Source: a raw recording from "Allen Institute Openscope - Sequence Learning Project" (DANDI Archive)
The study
Head-fixed mice on a running wheel passively watch three 2 s natural movie clips (A, B, C) while two-photon microscopy images four visual cortical areas, before, during and after training on the fixed order A-B-C. It asks whether cortical neurons come to predict a learned sequence, and whether any such prediction is common to several areas.

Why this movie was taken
One recording of many, not chosen for its content; clips and grey screen in random order, no earlier training on record. Awake male mouse 703100, 133 days, Cux2-CreERT2;Camk2a-tTA;Ai93: GCaMP6f in upper-layer excitatory neurons brightens when a cell fires. Anteromedial area (AM), 175 µm deep, single plane. Left: fluorescence, fixed contrast. Right: same field, dF/F against each pixel's median in this clip, 0% black to +68% white, so sustained brightness is hidden; flickering speckle is noise. 142 frames, 0-59.26 s, about 0.42 s apart, 4 raw frames averaged each; 1.21 µm pixels; smoothed, motion-corrected. Onsets (s): A 0.8, 4.8, 22.8, 34.8, 54.8; B -1.2, 8.8, 32.8, 36.8, 40.8, 46.8, 48.8; C 6.8, 18.8, 20.8, 26.8, 30.8, 38.8, 52.8, 58.8; grey at 2.8, 10.8-18.8, 24.8, 28.8, 42.8-46.8, 50.8, 56.8. Running: 3 s means of 9-28 cm/s.

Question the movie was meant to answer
Which cells change brightness, when, and does this relate to the clips, grey screen or running?

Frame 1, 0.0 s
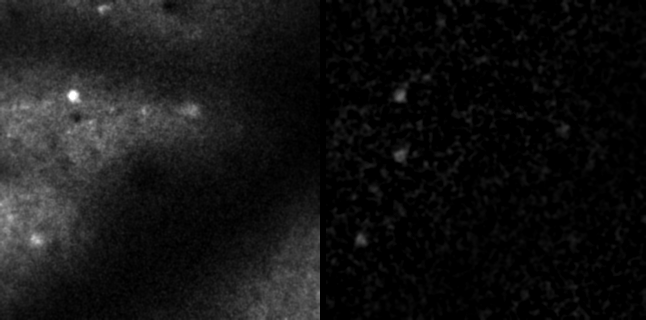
Excitatory neurons of layer 2/3 in area AM, a higher visual area, receive input from V1, other cortical areas and the thalamus, and many fire more or less with running as well as with vision. When one spikes, calcium enters and binds GCaMP6f, which brightens within tens to hundreds of milliseconds and dims over roughly a second, so each 0.4 s frame summarises recent firing. Shuffled clips in a mouse with no recorded training make this a test of ordinary visual and running responses, before any learned prediction.

The mouse is now about 1.2 s into clip B, and activity is sparse. Three soma-sized spots stand modestly above their own medians: the brightest cell in the upper neuropil band, a second some distance below it with no obvious raw counterpart, and the lower cell near the field's edge. They may be responding to B, carrying over earlier firing or following locomotion; one frame cannot say. The bright cell at the far end of the band is near its median, so its brightness is probably resting fluorescence or sustained activity. Hazy fluorescence between somata comes from axons and dendrites, while the broad dark bands are probably shadows of overlying vessels, where silence cannot be judged.

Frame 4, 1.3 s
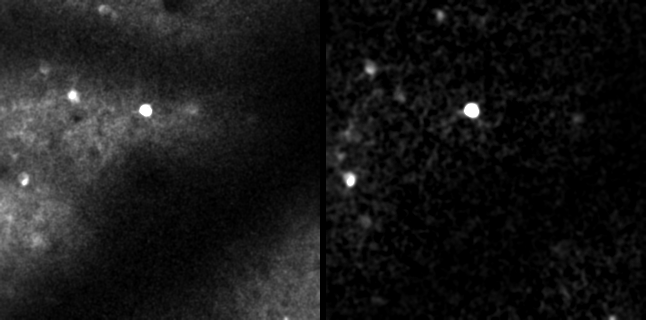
The active set of neurons has turned over around the switch from B to A, as one small group falls quiet and another begins firing. The brightest band cell and the one below it stayed active until 0.4 s; by 0.8 s the lower one was lost in the noise and the other was fading, as was the cell near the lower edge. That fits firing that ended late in B, with calcium being cleared.

A mid-band neuron, barely visible before, was already modestly bright at 0.8 s and exceeds the display ceiling by 1.3 s, which suggests a burst of spikes. Its early rise falls almost on A's onset, so averaging leaves open whether firing began before A could drive it. A cell near the field's left margin brightens strongly only at 1.3 s, and one at the band's upper edge more weakly; both timings suit a visual response to A. Locomotion or spontaneous firing remain possible, and A's return at 4.8 s will test this. Most of the tissue changes little, arguing against a global arousal surge.

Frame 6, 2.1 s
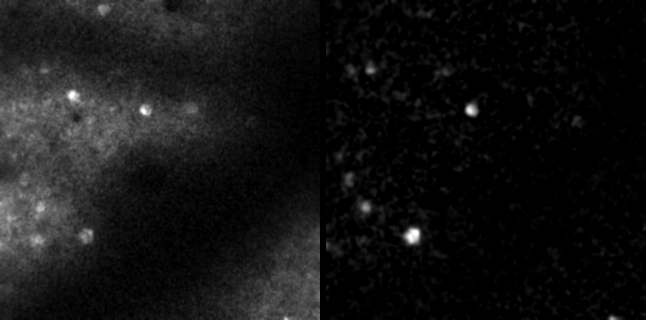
Neurons are taking turns within clip A, as those active early fall quiet while others begin firing about a second in. The cell near the left margin is already dimmer at 1.7 s and nearly back to its median by 2.1 s, as expected if a brief burst ended and calcium was cleared. The cell at the band's upper edge peaks at 1.7 s and then fades. The mid-band neuron stays above the display ceiling through 1.7 s and falls only afterwards, so it probably fired longer or more strongly.

Below the band, a neuron silent at 1.3 s appears at 1.7 s and is brighter still at 2.1 s, which suggests continued spiking. A smaller cell between it and the left margin becomes clear only at 2.1 s. Such staggering would fit cells tuned to particular moments of A's changing imagery, but one presentation cannot separate that from spontaneous or running-related firing. If the same order recurs after 4.8 s, the clip becomes the likelier cause.

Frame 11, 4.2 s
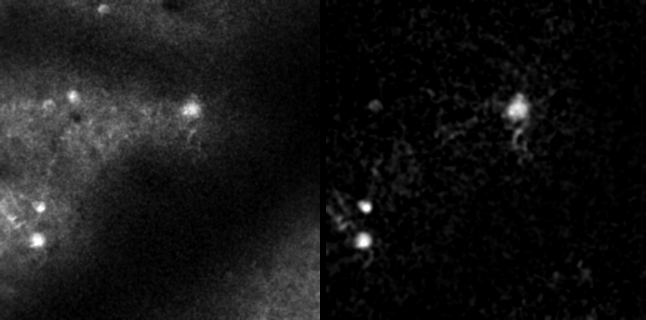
Grey screen does not silence this patch of AM: the neurons active during A quiet down and others take over. The cell below the band and the mid-band neuron dim sharply by 2.5 s, before A ends at 2.8 s, so the start of grey did not cause their decline. Two cells in the upper vessel shadow brighten around A's end, one already at 2.5 s and both at 2.9 s, so A's last images probably drive at least the first. A left-band neuron switches on at 2.9 s, peaks at 3.4 s and fades by 3.8 s. This could be a response to A's final images or its offset, or spontaneous firing.

About a second into grey, the small cell near the left margin fires again, more strongly than during A, followed at 4.2 s by its neighbour below. The far-end band cell starts brightening at 3.8 s and by 4.2 s has a thread-like process, probably a calcium-filled dendrite, so resting fluorescence alone does not explain its signal. This late clustering suggests running, arousal or internally generated activity. A focus shift is a poor explanation, because the fine structure of most surrounding tissue stays unchanged; the threads near the lower-left cells are probably their own dendrites.

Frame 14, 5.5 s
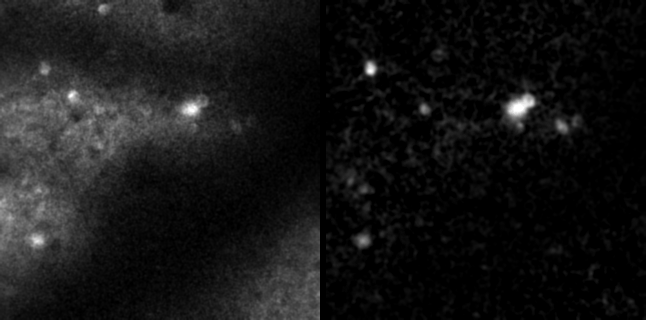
A's return recruits a new group of neurons as the late-grey group falls quiet. The small cell near the left margin dims by 4.6 s, before A begins at 4.8 s, so A did not end its activity; its neighbour below fades more slowly. The far-end band cell stays bright across the switch, so A did not start its firing, although it may sustain it. Its thread fades while the soma stays bright, probably because thin dendrites clear calcium faster.

A neuron beyond the band's end is already clearly active at 5.0 s, about 0.2 s into A, and holds that level at 5.5 s; that onset is early enough that visual drive is possible but not certain. One touching the far-end cell and one at the band's upper edge switch on at 5.5 s, timings that suit visual drive. The upper-edge cell lies exactly where one was active at this point in the first A, a repeat favouring tuning to A. The mid-band neuron's strong early burst does not recur, so that response may have been spontaneous, running-related or unreliable.

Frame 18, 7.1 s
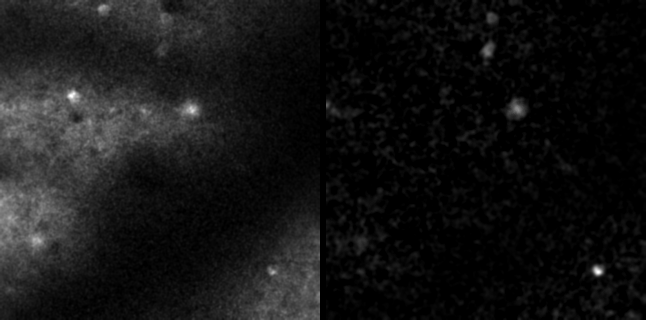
Most neurons recruited by A fall quiet well before it ends at 6.8 s, so they probably fired briefly early in the clip. The upper-edge cell dims by 5.9 s and is lost in the noise by 6.3 s, as is the neuron touching the far-end cell. The upper-edge cell's rise and fall, within about a frame of its first-A timing, strengthens the case for tuning to A. The neuron below the band, which followed it in the first A, does not clearly return, so the earlier staggered order was not fully clip-locked. The far-end cell declines more slowly, perhaps with tapering spikes or a larger calcium load to clear.

Around the switch to C, two cells across the upper vessel shadow appear faintly at 6.7 s. The lower of them strengthens by 7.1 s and lies where a cell lit at 2.9 s, at the same point after the first A began, so A's last images or its offset are its likelier drive. The other was not active then, and its start is too close to the switch to assign. A neuron in the opposite lower tissue switches on abruptly at 7.1 s, which fits fast visual drive by C.

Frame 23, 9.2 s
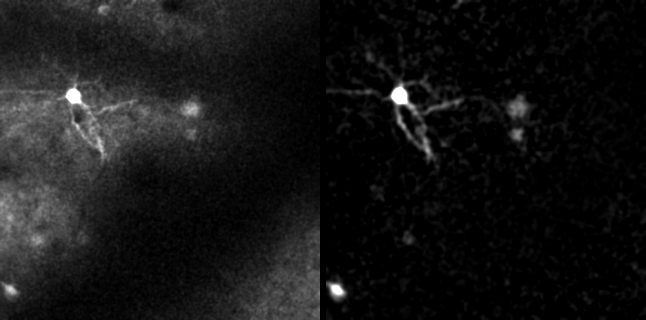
The brightest band cell has fired a burst strong enough to load much of its dendritic tree with calcium, about 0.4 s into B. It was quiet until 8.4 s and only modestly bright at 8.8 s, as B began. By 9.2 s its soma far exceeds the display ceiling and several branches glow. In other pyramidal cells, spikes travelling back into dendrites open calcium channels there, probably the cause here. Focus shift is unlikely, as the fine structure of tissue away from this cell stays the same. The far-end cell, nearly back at its median by 8.8 s, also re-brightens at 9.2 s, so it can fire while a clip plays. The brightest cell was active late in the earlier B too, a hint of B preference, but its rise began too near the switch to exclude running or spontaneous firing.

During C the responses were brief and staggered: the lower-tissue neuron was fading by 7.6 s, then a neuron below the band and one beneath the far-end cell lit at 8.0 s, with a faint one-frame rise in a cell just below the brightest one. A compact spot beneath the brightest cell followed at 8.4-8.8 s. A lower-corner neuron lit strongly at 8.8 s, with a fine process, probably its dendrite, which faded before the soma. That onset is also too early to credit to B.

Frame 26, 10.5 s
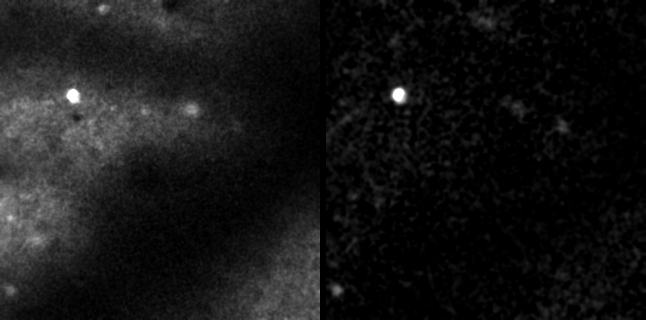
The strongly active band cell clears calcium from its dendrites well before its soma, all while B is still playing. Its branches are dimmer by 9.7 s and lost by 10.1 s, but the soma stays above the display ceiling through 10.5 s. Thin dendrites, with much membrane for their volume, probably pump calcium out faster. The soma may simply have more to clear, or may still be firing at a rate that no longer fills the branches; the ceiling hides which.

The other cells mostly fall quiet: the one beneath the far-end cell is gone by 9.7 s, and the far-end and lower-corner cells fade steadily, so B's end at 10.8 s did not cause these declines. The neuron beyond the band's end switches on at 9.7 s, about 0.9 s into B, then weakens by 10.5 s. It also fired early in the second A, so it is not selective for A alone. A faint rise across the neuropil at 10.5 s is too weak to call arousal.

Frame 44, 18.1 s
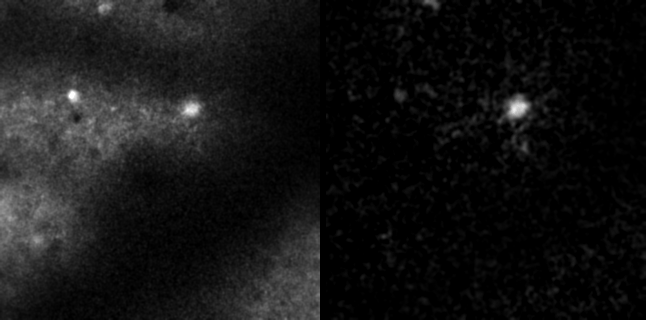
During the eight-second grey stretch this patch of AM stays sparsely active, so single neurons keep firing with no image change to drive them. The left-band neuron that fired just after the first A switches on again at 10.9 s, about 0.1 s into grey, exceeds the display ceiling by 11.3 s, dims sharply by 12.2 s and is lost by 13.4 s. The same neuron starting at grey onset after both A and B makes a response to clip offset plausible, though two cases do not establish it.

The brightest band cell dims but stays modestly above its median until 18.1 s, with a small upturn peaking at 16.4 s. GCaMP6f should clear far sooner, so it probably keeps firing at a low rate.

The far-end cell rises modestly at 15.6-16.0 s, together with the cell beneath it and the one below the band. It returns near its median, then brightens strongly at 18.1 s, before C begins. It was also active in the earlier grey, but did not fire in the first seconds of this one, which points to running, arousal or internal input rather than grey onset alone. Faint haze and branches around it are probably its dendrites, since the tissue elsewhere keeps its fine structure.

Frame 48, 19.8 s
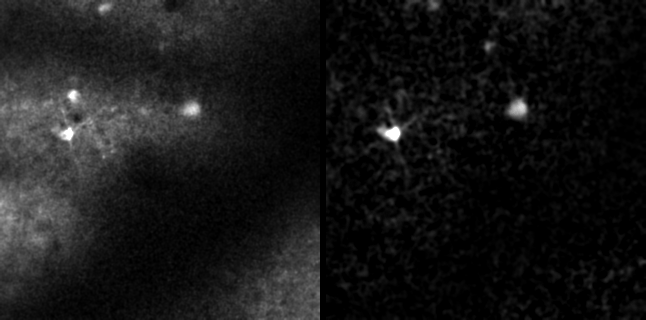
C's return coincides with a powerful burst in a neuron just below the brightest band cell, while activity that built up during grey runs down. The neuron was quiet through 18.9 s, but by 19.8 s, about a second into C, its soma exceeds the display ceiling and thin dendrites radiate from it. Spikes probably carried calcium entry into the dendrites, as in the band cell during B. A faint patch at 19.3 s lies at its side lobe, either a thick dendrite or an adjoining cell that began slightly earlier. The delay suits tuning to a later moment of C, but spontaneous or running-related firing remain possible; C's repeat at 20.8 s will test this.

A cell in the upper vessel shadow appears modestly at 19.3 s and weakens by 19.8 s. It may be one of the pair active around the first C, a tentative recurrence.

The far-end cell was near its peak by 18.5 s, before C, and then faded. Its surrounding haze vanished first, as expected if thin dendrites cleared calcium sooner.

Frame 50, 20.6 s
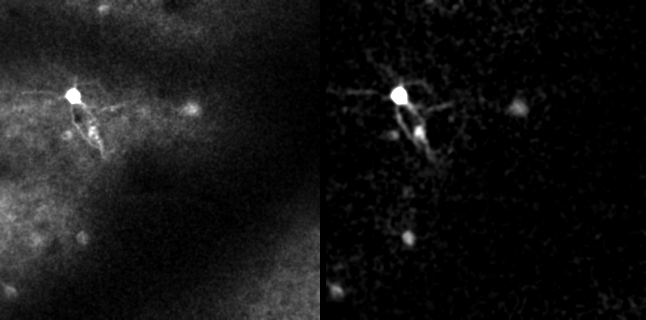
The brightest band cell fires another dendrite-filling burst, but this time late in C, which weakens the earlier hint that it prefers B. Its soma passes the display ceiling by 20.2 s, and by 20.6 s calcium fills several branches, probably because spikes propagated back into them. The previous burst started around the end of the first C and peaked early in B, so late-C imagery could have triggered both, though the present onset comes several tenths of a second earlier in the clip. The compact spot brightening along its descending branches is probably a second soma: it was lit at 8.4-8.8 s, before these branches filled, also late in C.

A neuron below the band also lights at 20.2 s, and one near the lower corner at 20.6 s. They lie where cells were active late in the first C, so their order repeats at similar delays, favouring C over a chance burst; running remains possible. The neuron just below the brightest cell loses its dendritic signal by 20.2 s and is well down by 20.6 s, so its firing probably ended while C was still playing.

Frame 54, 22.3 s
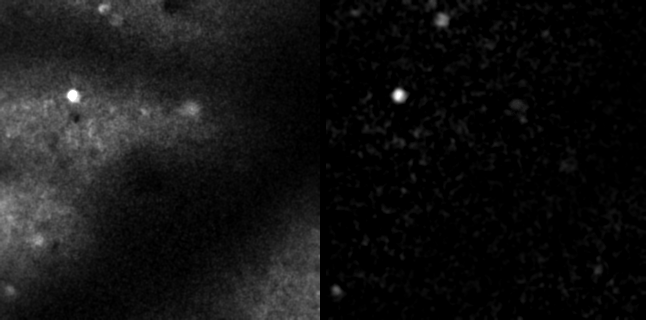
The second C fails to re-evoke the first C's bursts so far, which weakens the case for tuning to C. The neuron just below the brightest band cell fired about a second into the last clip, but stays quiet at 21.9 and 22.3 s, at or past that delay. The cell below the band and the brightest cell, which both lit 1.4 s into that clip, also show no new rise by 22.3 s. Adaptation to an immediate repeat could hide tuning, but spontaneous or running-related firing is now equally plausible.

The compact spot among the dendrites is probably a second soma, because it stays bright through 21.4 s after the branches clear by 21.0 s; it then vanishes by 21.9 s, implying its spikes stopped abruptly. The brightest soma dims more slowly. The below-band and lower-corner cells peak at 21.0 s, continuing activity begun before the switch, then decline.

A cell beyond the upper vessel shadow, barely detectable at 21.9 s, becomes clear at 22.3 s, late in C.

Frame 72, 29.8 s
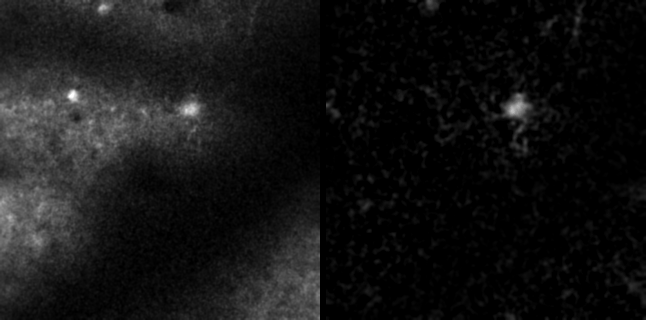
A third A again recruits a neuron at the band's upper edge, the strongest clip-locked response so far. It is quiet at 22.3 s, bright with a descending process 0.7 s into A, and gone by 24.8 s. It sits exactly where the cell lit in the first two A's, so tuning to A's early imagery is now more likely than chance. As this A ends at 24.8 s, a cell in the upper vessel shadow lights, as one in the same place did around the end of both earlier A's. The brightest band cell fades through A, clearing calcium from activity begun earlier.

The second soma beneath that cell lights again at 22.7 s, 1.9 s into C, near its earlier late-C timings, and once more at 27.3 s, 0.5 s into the next C; it is gone by 28.6 s. The neuron below the band does not follow C this time: it lights at 26.5 s, 0.3 s before C begins. The brightest cell has no late-C burst, and since grey preceded this C, adaptation to an immediate repeat cannot explain its absence.

The far-end cell rises from 29.4 s and fires strongly about a second into grey at 29.8 s, with branches below it probably calcium-filled. It was quiet throughout the preceding grey, so grey alone is insufficient; running or internal state may matter. A thread beyond the upper vessel shadow appears in both greys, so it probably belongs to another neuron.

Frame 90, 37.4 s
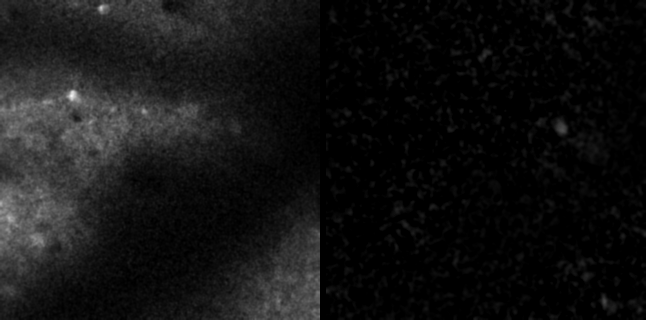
Clip A again drives its two most regular neurons, one of them weakly. The upper-edge cell rises at 35.3 s and peaks 0.9 s into A at 35.7 s, at about 20% dF/F against roughly 50-60% in the earlier A's, so its timing is steadier than its strength. A cell in the upper vessel shadow follows faintly around A's end, peaking at 37.0 s, at the place and delay seen after each earlier A.

A neuron beyond the band's end is active 0.8 s into B (33.6 s) and again, more weakly, 0.6 s into its return (37.4 s). It also rises 0.5 s into the intervening A (35.3 s), as it did early in the second A, so it prefers the early part of A and B rather than B alone.

The neuron below the band behaves differently. It fires from 33.2 s, 0.4 s into B, and re-brightens at 34.9 and 36.1 s, staying active across the B-to-A switch, then is lost by 37.0 s. Repeated spiking linked to internal state or running fits better than tuning to one clip. A close neighbour fired late in C, at 32.4 s. A neuron near the left of the band bursts above the display ceiling at 34.0-34.5 s, late in B; its fading signal at 34.9 s therefore began during B. The far-end cell fades from its grey-period burst by early C.

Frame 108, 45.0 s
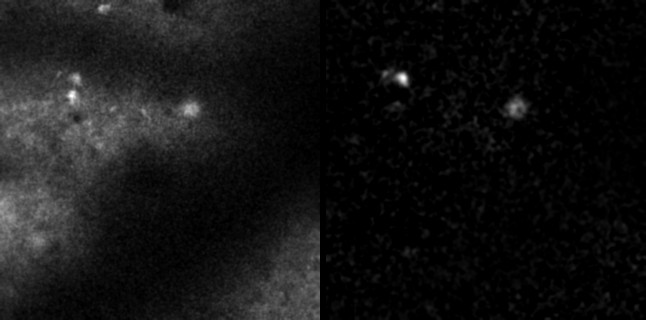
Different neurons take over as clip C gives way to B and then grey, and some repeats now look meaningful. A neuron below the brightest band cell starts at 39.5 s and by 39.9 s, 1.1 s into C, bursts hard enough to light thin processes, probably its dendrites. It is the one that burst about a second into C at 19.8 s, and it has not fired in A, B or grey; yet three of the C's in between left it silent, so unreliable C tuning fits best. The cell beneath the far-end cell fires too, at nearly its delay in the first C; its modest signal at 42.4 s suggests later spikes, since GCaMP6f should have cleared.

The left-band neuron is active 0.4 s into B, so it does not need grey. From 43.3 s, 0.5 s into grey, two spots near the band's upper edge brighten together, possibly a soma and dendrite or two cells. They are separate from the upper-edge cell that fires in A, which stays silent here. The far-end cell rises from 44.1 s, 1.3 s into grey, peaks at 44.6 s and is fading by 45.0 s. That delay resembles those in the greys at 3.8 s and 29.4 s, so grey may permit or promote its firing, but other greys without a burst show that internal state or running probably also matters.

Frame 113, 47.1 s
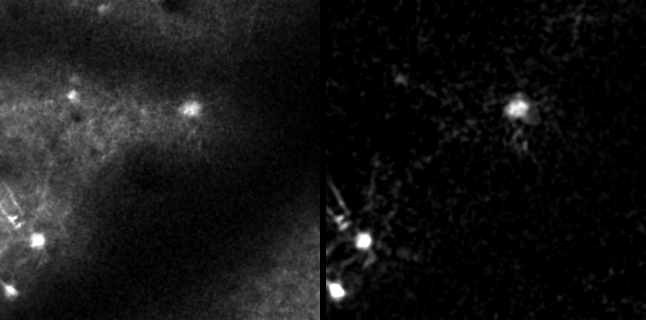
Several neurons fire together around the end of grey, and their order argues against clip B starting it. The far-end cell faded until 45.8 s, then re-brightened by 46.7 s with a branch below it. The lower-corner cell exceeded the display ceiling in the same frame, which sits right at B's onset (46.8 s), too early for a confident visual response. A lower-left neuron, only faint at 46.7 s, follows, passing the ceiling at 47.1 s; about 0.3 s into B, it could be visually driven or part of the same episode. Fine processes around these lower cells are probably calcium-filled dendrites.

The same lower-left neuron fired with the far-end cell and its process at 4.2 s, also in grey, and threads near the left margin lit in the same places then. That recurrence suggests they are dendrites of this neuron or of a regular partner, and that running, arousal or internally generated activity recruits the group. The tissue's fine structure elsewhere stays unchanged, so a focus shift is not needed to explain them. One of the two grey-period spots near the band's upper edge meanwhile fades steadily, consistent with its firing having ended during grey.

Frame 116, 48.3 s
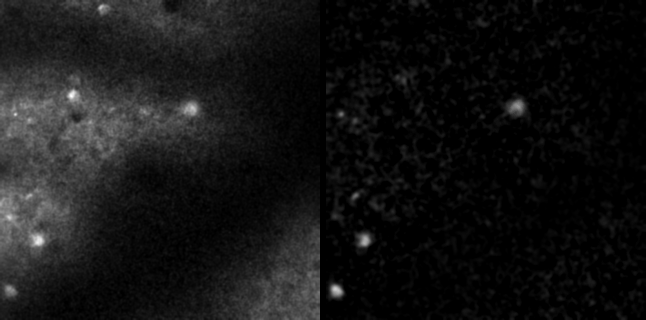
The group that fired around the end of grey is now quieting while B still plays, so B neither sustains its activity nor, by ending, causes the decline. The far-end cell and the two lower-left neurons dim stepwise from 47.5 to 48.3 s; the cell at the field's corner stays above the display ceiling longest, suggesting a larger calcium load or later spikes. All three remain above their medians, as expected if spiking has slowed and the somata are still clearing.

The fine processes nearly all vanish within one frame, by 47.5 s, while the somata stay bright. Thin dendrites with much membrane for their volume can clear calcium that quickly. The tissue's fine structure outside the active lower-left patch does not change as they appear and vanish, which argues against a focus shift.

The neuron beyond the band's end gives only a weak rise 0.7 s into B, at its usual delay, so its B response varies in strength and is hard to separate from noise here. Specks in the left tissue at 48.3 s are too small and weak to call cells.

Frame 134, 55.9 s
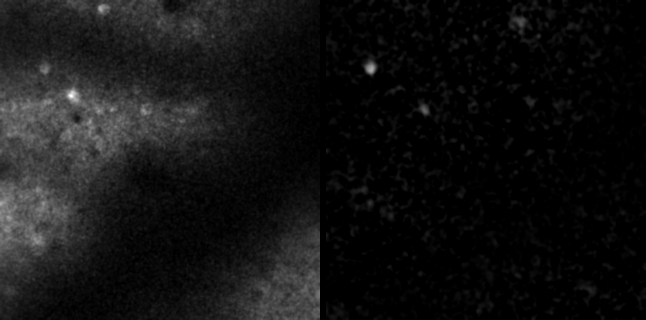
Clip-related patterns return in C and then A. The neuron just below the brightest band cell bursts at 53.8 s, 1.0 s into C, with several dendrites filled, as it did at this delay at 19.8 and 39.9 s. The second soma beside it, also below the brightest cell, is modestly active 0.6 s into C (53.4 s) and exceeds the display ceiling by 54.6 s, 1.8 s in, then is lost by 55.5 s. Both delays match its earlier firing: about 0.5 s in at 27.3 s, and late in C at 20.6 and 22.7 s. Such repeats favour tuning to moments of C, although neither cell answers every C. The upper-edge neuron lights at 55.5 s, 0.7 s into A, and is dimming by 55.9 s. It has now responded in all five A's, so A is its likeliest drive.

Between these, several cells, including a strongly active one beside the brightest band cell, are lit together at 50.9 s. Only 0.1 s into grey, some probably began firing during B. The left-band neuron is among them and stays above the display ceiling from 51.3 to 52.1 s. It has now fired at grey onset after both A and B, suggesting a link to clip endings or internal state, though the greys at 24.8, 28.8 and 42.8 s did not recruit it. The lower-left cell also re-brightens in grey from 51.3 s, while the far-end cell stays near its median, confirming that grey alone does not drive it.

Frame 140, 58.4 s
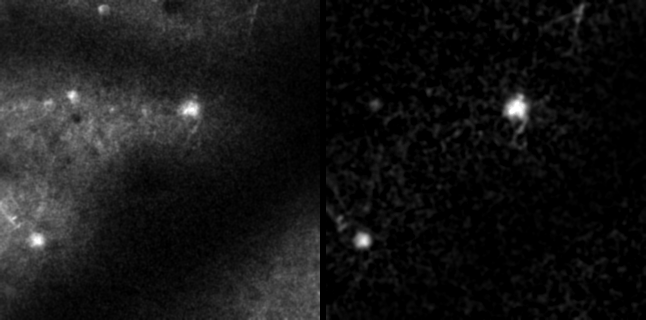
The grey-period group fires again before C begins at 58.8 s, so no clip onset starts it. The far-end cell is quiet at 57.2 s, shows a haze and branches below it at 57.6 s, and nears or exceeds the display ceiling by 58.0-58.4 s. The lower-left neuron joins abruptly at 58.4 s. The same two cells fired together near 4.2 s and 47 s, favouring running, arousal or internal input. The threads near the left margin reappear in their earlier places with the lower-left neuron, as expected of its dendrites or a regular partner's; a thread beyond the upper vessel shadow also returns. The tissue elsewhere keeps its fine structure, so a focus shift is unlikely.

Earlier events look more clip-related. The upper-edge cell is lost by 56.7 s, before A ends. Two cells in the upper vessel shadow are lit at 56.7 s, 1.9 s into A. They are the pair lit around the end of the first A, and one of them has now fired around the end of all five A's, so late-A imagery or its offset is a likely drive, and C is not needed. The left-band neuron brightens 0.4 s into grey and fades by 58.4 s, as after the first A, strengthening a link to A's ending.

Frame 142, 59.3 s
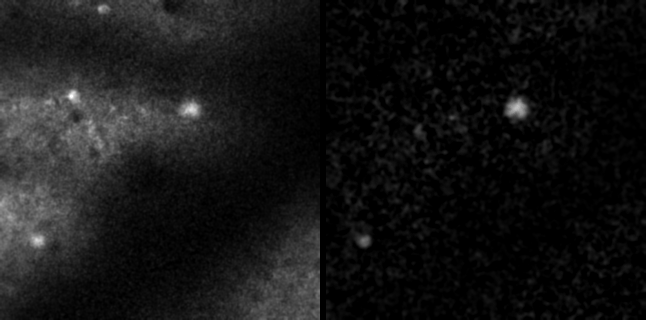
The grey-period group is already running down as C begins, so C neither started its firing nor clearly sustains it. The lower-left neuron dims by 58.8 s, too close to C's onset for suppression by its images, and drops further by 59.3 s, as expected after a brief burst that appeared in a single frame. The far-end cell fades more slowly and stays well above its median, with a larger calcium load or some later spikes. Its branches fade by 58.8 s along with most of the left-margin threads, while the thread beyond the vessel shadow weakens and is then lost. Faster clearance in thin processes explains this; the unchanged structure of the tissue elsewhere gives no support for a focus shift.

The second soma beneath the brightest band cell rises faintly at 59.3 s, 0.5 s into C, its early-C delay; one weak frame is only suggestive. The neuron beside it fires about a second into C, so this does not test it. Over the minute, the upper-edge cell early in A and the vessel-shadow cell at A's end, each in five of five A's, are the best clip-related evidence, whereas the far-end cell's mostly grey-period bursts suggest internal state, lack of images or running, which only a frame-by-frame running trace could separate.

